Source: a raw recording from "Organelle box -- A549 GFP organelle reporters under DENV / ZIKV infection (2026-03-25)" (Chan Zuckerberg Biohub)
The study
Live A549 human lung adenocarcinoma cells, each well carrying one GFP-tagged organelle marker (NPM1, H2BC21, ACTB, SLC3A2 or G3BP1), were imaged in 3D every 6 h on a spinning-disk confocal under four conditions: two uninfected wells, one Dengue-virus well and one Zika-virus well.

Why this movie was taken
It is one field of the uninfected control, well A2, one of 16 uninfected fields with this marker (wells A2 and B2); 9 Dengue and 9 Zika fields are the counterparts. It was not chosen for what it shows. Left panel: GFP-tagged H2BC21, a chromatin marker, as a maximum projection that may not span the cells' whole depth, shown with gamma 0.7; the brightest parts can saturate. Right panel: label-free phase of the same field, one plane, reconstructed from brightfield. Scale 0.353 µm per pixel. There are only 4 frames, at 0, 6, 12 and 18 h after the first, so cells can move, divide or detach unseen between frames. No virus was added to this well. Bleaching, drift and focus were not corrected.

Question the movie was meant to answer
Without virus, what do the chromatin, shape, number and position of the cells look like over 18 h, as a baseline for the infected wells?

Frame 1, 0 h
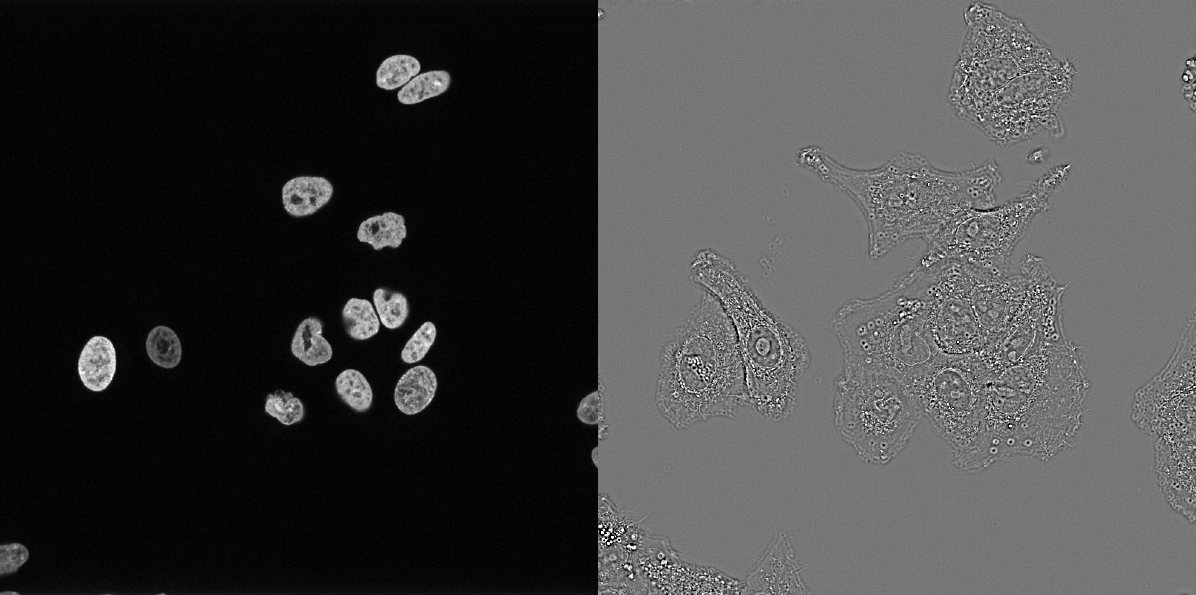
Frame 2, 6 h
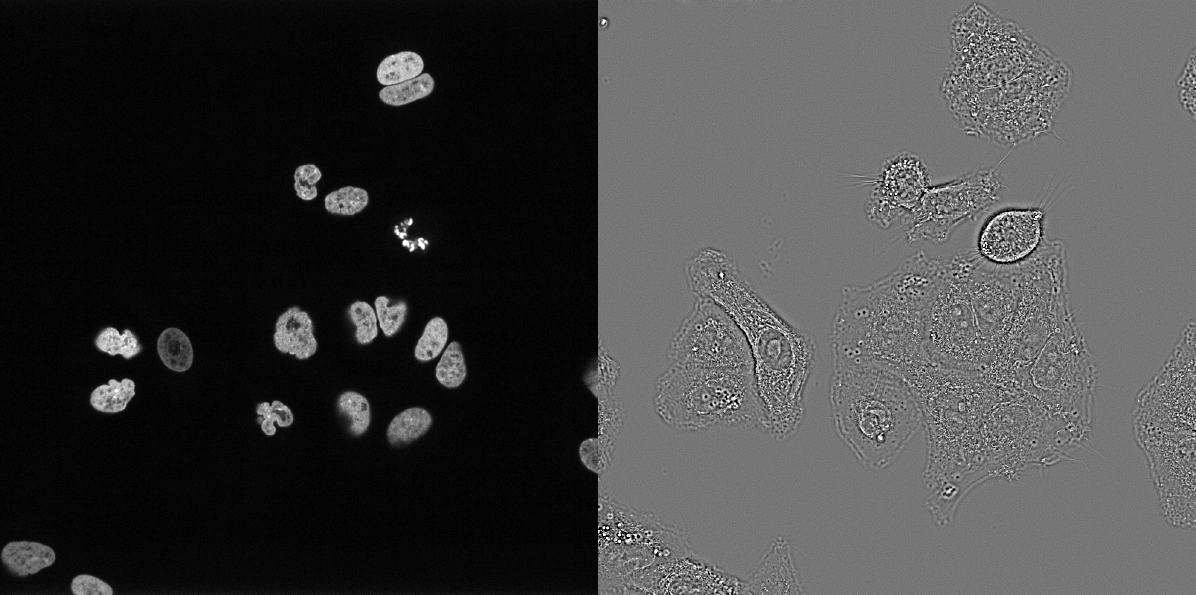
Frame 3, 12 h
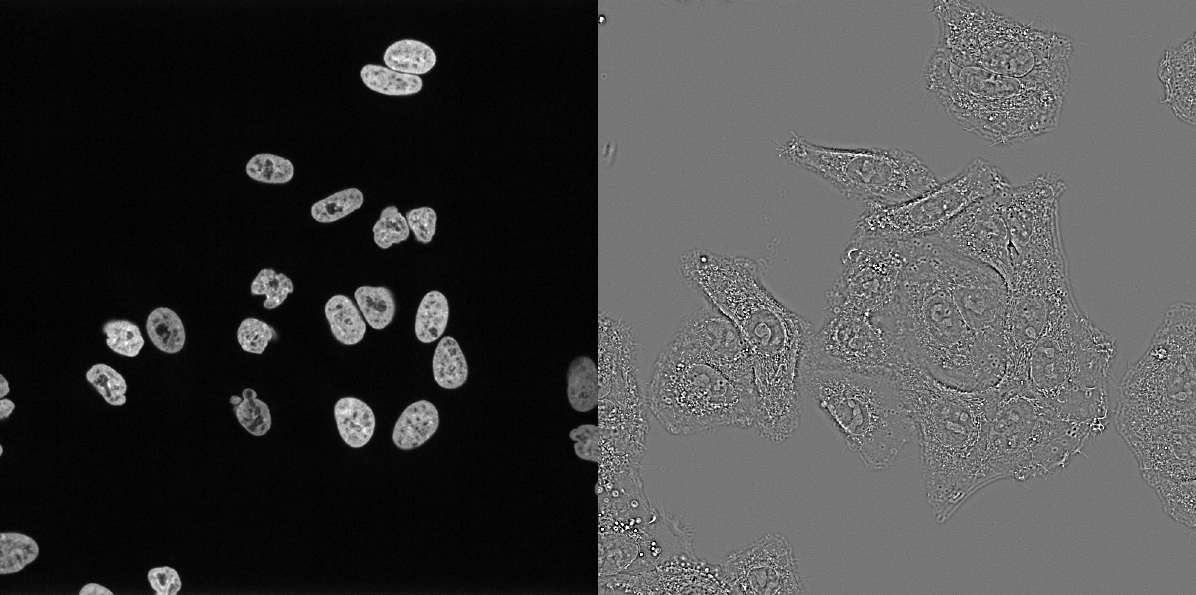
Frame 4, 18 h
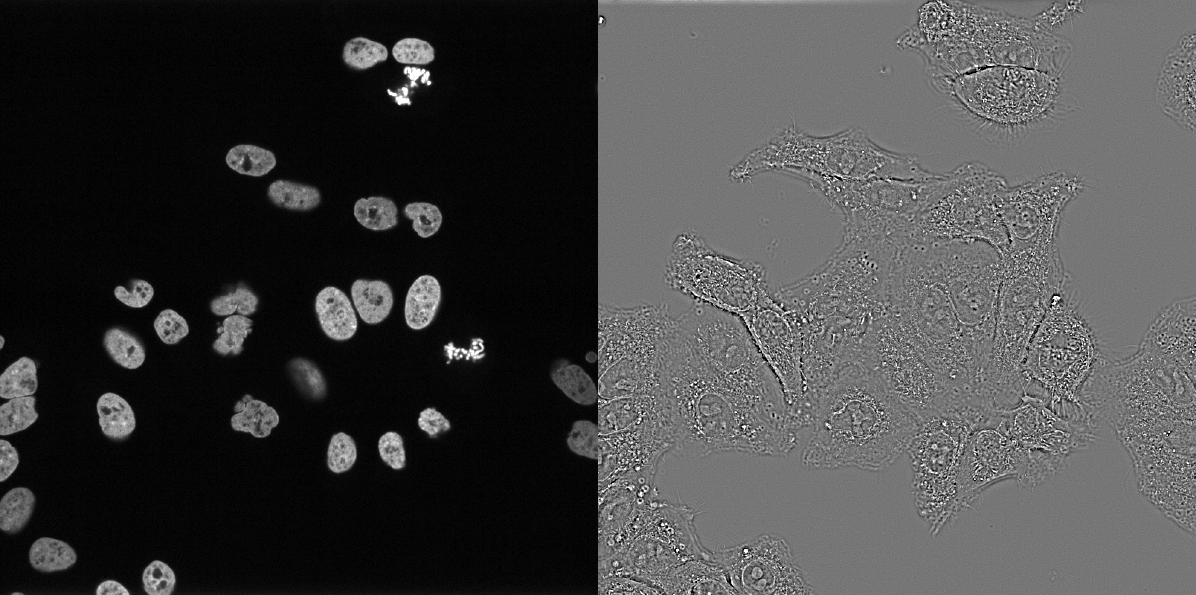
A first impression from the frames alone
Nuclear irregularity may be passed from mother to daughters through mitosis. Frames: the deeply clefted nucleus at the island's left (0 h), still ruffled at 6 h, is replaced by two nuclei that stay lobed and budded at 12 and 18 h. The scalloped nucleus above the island probably gave the rounded 6 h cell and then a pair with one lobed member; one of the pair is still notched at 18 h. The smooth bright left-hand nucleus and the near-smooth nucleus above the island gave daughters that began notched but became ovals. Knowledge: the envelope is dismantled at mitosis, so shape itself cannot simply be copied. Inference: something that survives division, such as lamin level, ploidy, chromosome number or cytoskeletal load, may set whether a nucleus smooths. The earlier notes say smoothing is not universal but do not link its failure to the mother's shape. There are only four informative families, the scalloped one became partly oval, and the smooth dim mother's hooked daughter is too recent to judge.

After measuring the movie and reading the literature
Nuclear irregularity is not clearly inherited through mitosis
One lobed nucleus seemed to give two lobed daughters, but in 16 hand-linked families 8 of 11 smooth mothers also gave a lobed newborn, most newborn nuclei then became smoother, and only a weak, unproven family resemblance remained 6 to 12 hours after division.

What cannot be tested comes first. With frames 6 h apart and no lamin or DNA stain, parentage and age are inferred and cause is untested. The test of inheritance came out weak and undecided.

The first reader saw a lobed nucleus give two lobed nuclei, while smooth nuclei gave notched daughters that became oval. The shapes are real. The clefted island mother (solidity 0.955) is followed by daughters still lobed at 18 h (0.928, 0.909), though these are out of focus. The bright smooth mother (0.987) gives notched daughters (0.922, 0.943) that reach about 0.98. The contrast survives changes of threshold and blur.

In this movie the link rests on 1 of 2 irregular mothers. The scalloped mother's daughters smoothed as well as the smooth mother's (means 0.968 and 0.969), and the dim smooth mother gave a hooked daughter (0.884).

I linked 16 families by eye in five movies: 10 uninfected, 6 in one Zika field. In the first frame after division the mother's shape predicted nothing (rho 0.02); 8 of 11 smooth mothers had at least one lobed newborn. By the next frame mean solidity had risen in 12 of 14 families. There a weak trend appears: 3 of 4 irregular mothers and 3 of 10 smooth mothers had a lobed daughter (p 0.17), and rho is 0.49 (p 0.03; 0.054 when shuffled within movies; 0.40, p 0.09, without the family that prompted the idea). Sisters are alike at that frame (p 0.03) but share age, place and focus.

A control cuts both ways. The same non-dividing nucleus 6 h apart correlates at only 0.46. The measure therefore finds real persistence, but faintly, and a mother-daughter trend of similar size cannot be dismissed.

Exceptions are plain: a smooth mother in the Zika field has a daughter still clefted at 18 h, and a bilobed uninfected mother has near-smooth newborns. Two island nuclei smoothed without dividing, and one beside the lobed family stayed lobed for 18 h without dividing.

My reading, at about 65 percent, is that nuclei re-form irregular and mostly smooth, with local or single-cell conditions deciding the rest. Projection, tilt and blur could distort single values but not the whole contrast.

The nearest paper opened, PMC13761373, reports blebs arising soon after mitosis that persist or are reabsorbed; PMC10308086 explains smoothing on spreading; PMC2222239 shows no inheritance of induced outgrowths in yeast. What is seen here is a new case of that known kind. Inheritance itself I did not find in print, nor establish.

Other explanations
1. A heritable cell property (lamins, ploidy, karyotype) limits smoothing: about 25 percent.
For: the next-frame trend above; positive in every leave-one-out (0.39-0.63); uninfected only 0.54 (n=8, p 0.08); sisters alike at the next frame (mean difference 0.014 against 0.021 shuffled within movies, p 0.03, n=13).
Against: without family A, which prompted the idea, rho is 0.40 (p 0.09; 0.11 within movies) and 0.38 in uninfected (p 0.21). First-frame sisters are not alike (p 0.27). Sisters share age, place and focus. Tests uncorrected; linking unblinded.

2. Shared surroundings make mother and daughters alike: part of the best explanation. For: the lobed non-dividing neighbour of A; groups of lobed nuclei. Not separable here from shared clone, and crowding was not measured.

3. Projection, focus or mask artefact: about 5 percent for the whole contrast. The maximum projection may miss depth and merge tilted lobes, and several nuclei are blurred. It could make single values wrong, including A's at 18 h; A's lobes are plain at 12 h and in phase-matched crops.

4. Wrong parentage: low for A-D, moderate for some families elsewhere.

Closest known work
Nearest opened: PMC13761373. Nuclear blebs in mouse fibroblasts usually form within 12 h after mitosis and last to the next mitosis or are reabsorbed; its authors suggest breakdown at mitosis is needed to restore normal shape. Same: irregularity early after mitosis, partial recovery. Differs: blebs, not lobes; no mother-daughter shape comparison in the passages read.
PMC10308086 (opened): excess lamina area folds in rounded cells and smooths on spreading. Same: a mechanism for smoothing. Differs: no lineages in passages read.
PMC2222239 (opened): Esc1p-induced envelope outgrowths in budding yeast are not inherited. Same question; closed mitosis, different structure.
PMC8534263, PMC6299096, PMC6039982 (abstracts only): lobed nuclei after ZO-2 loss; lineage correlations in timing; A549 pedigrees under a toxin. As far as the abstracts say, none tests mother-daughter nuclear shape.
What would be left as new is a mother-daughter correlation of irregularity in human cells, which I did not find in print and did not establish.

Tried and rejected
Loose global threshold smoothed contours; replaced by local half-maximum masks. Left out as ambiguous or unmeasurable: bottom of the main island, uninfected2_2 mother at top (blurred, then merged daughters), multilobed clusters, most of uninfected2_8, a two-mother group in the Zika field, and the whole Dengue field. Linking was manual and unblinded, so selection bias is possible. Not possible here: short-interval parentage, exact time since division, lamin and DNA stains. Not done: a crowding measurement and the other 12 uninfected fields, which were not available.

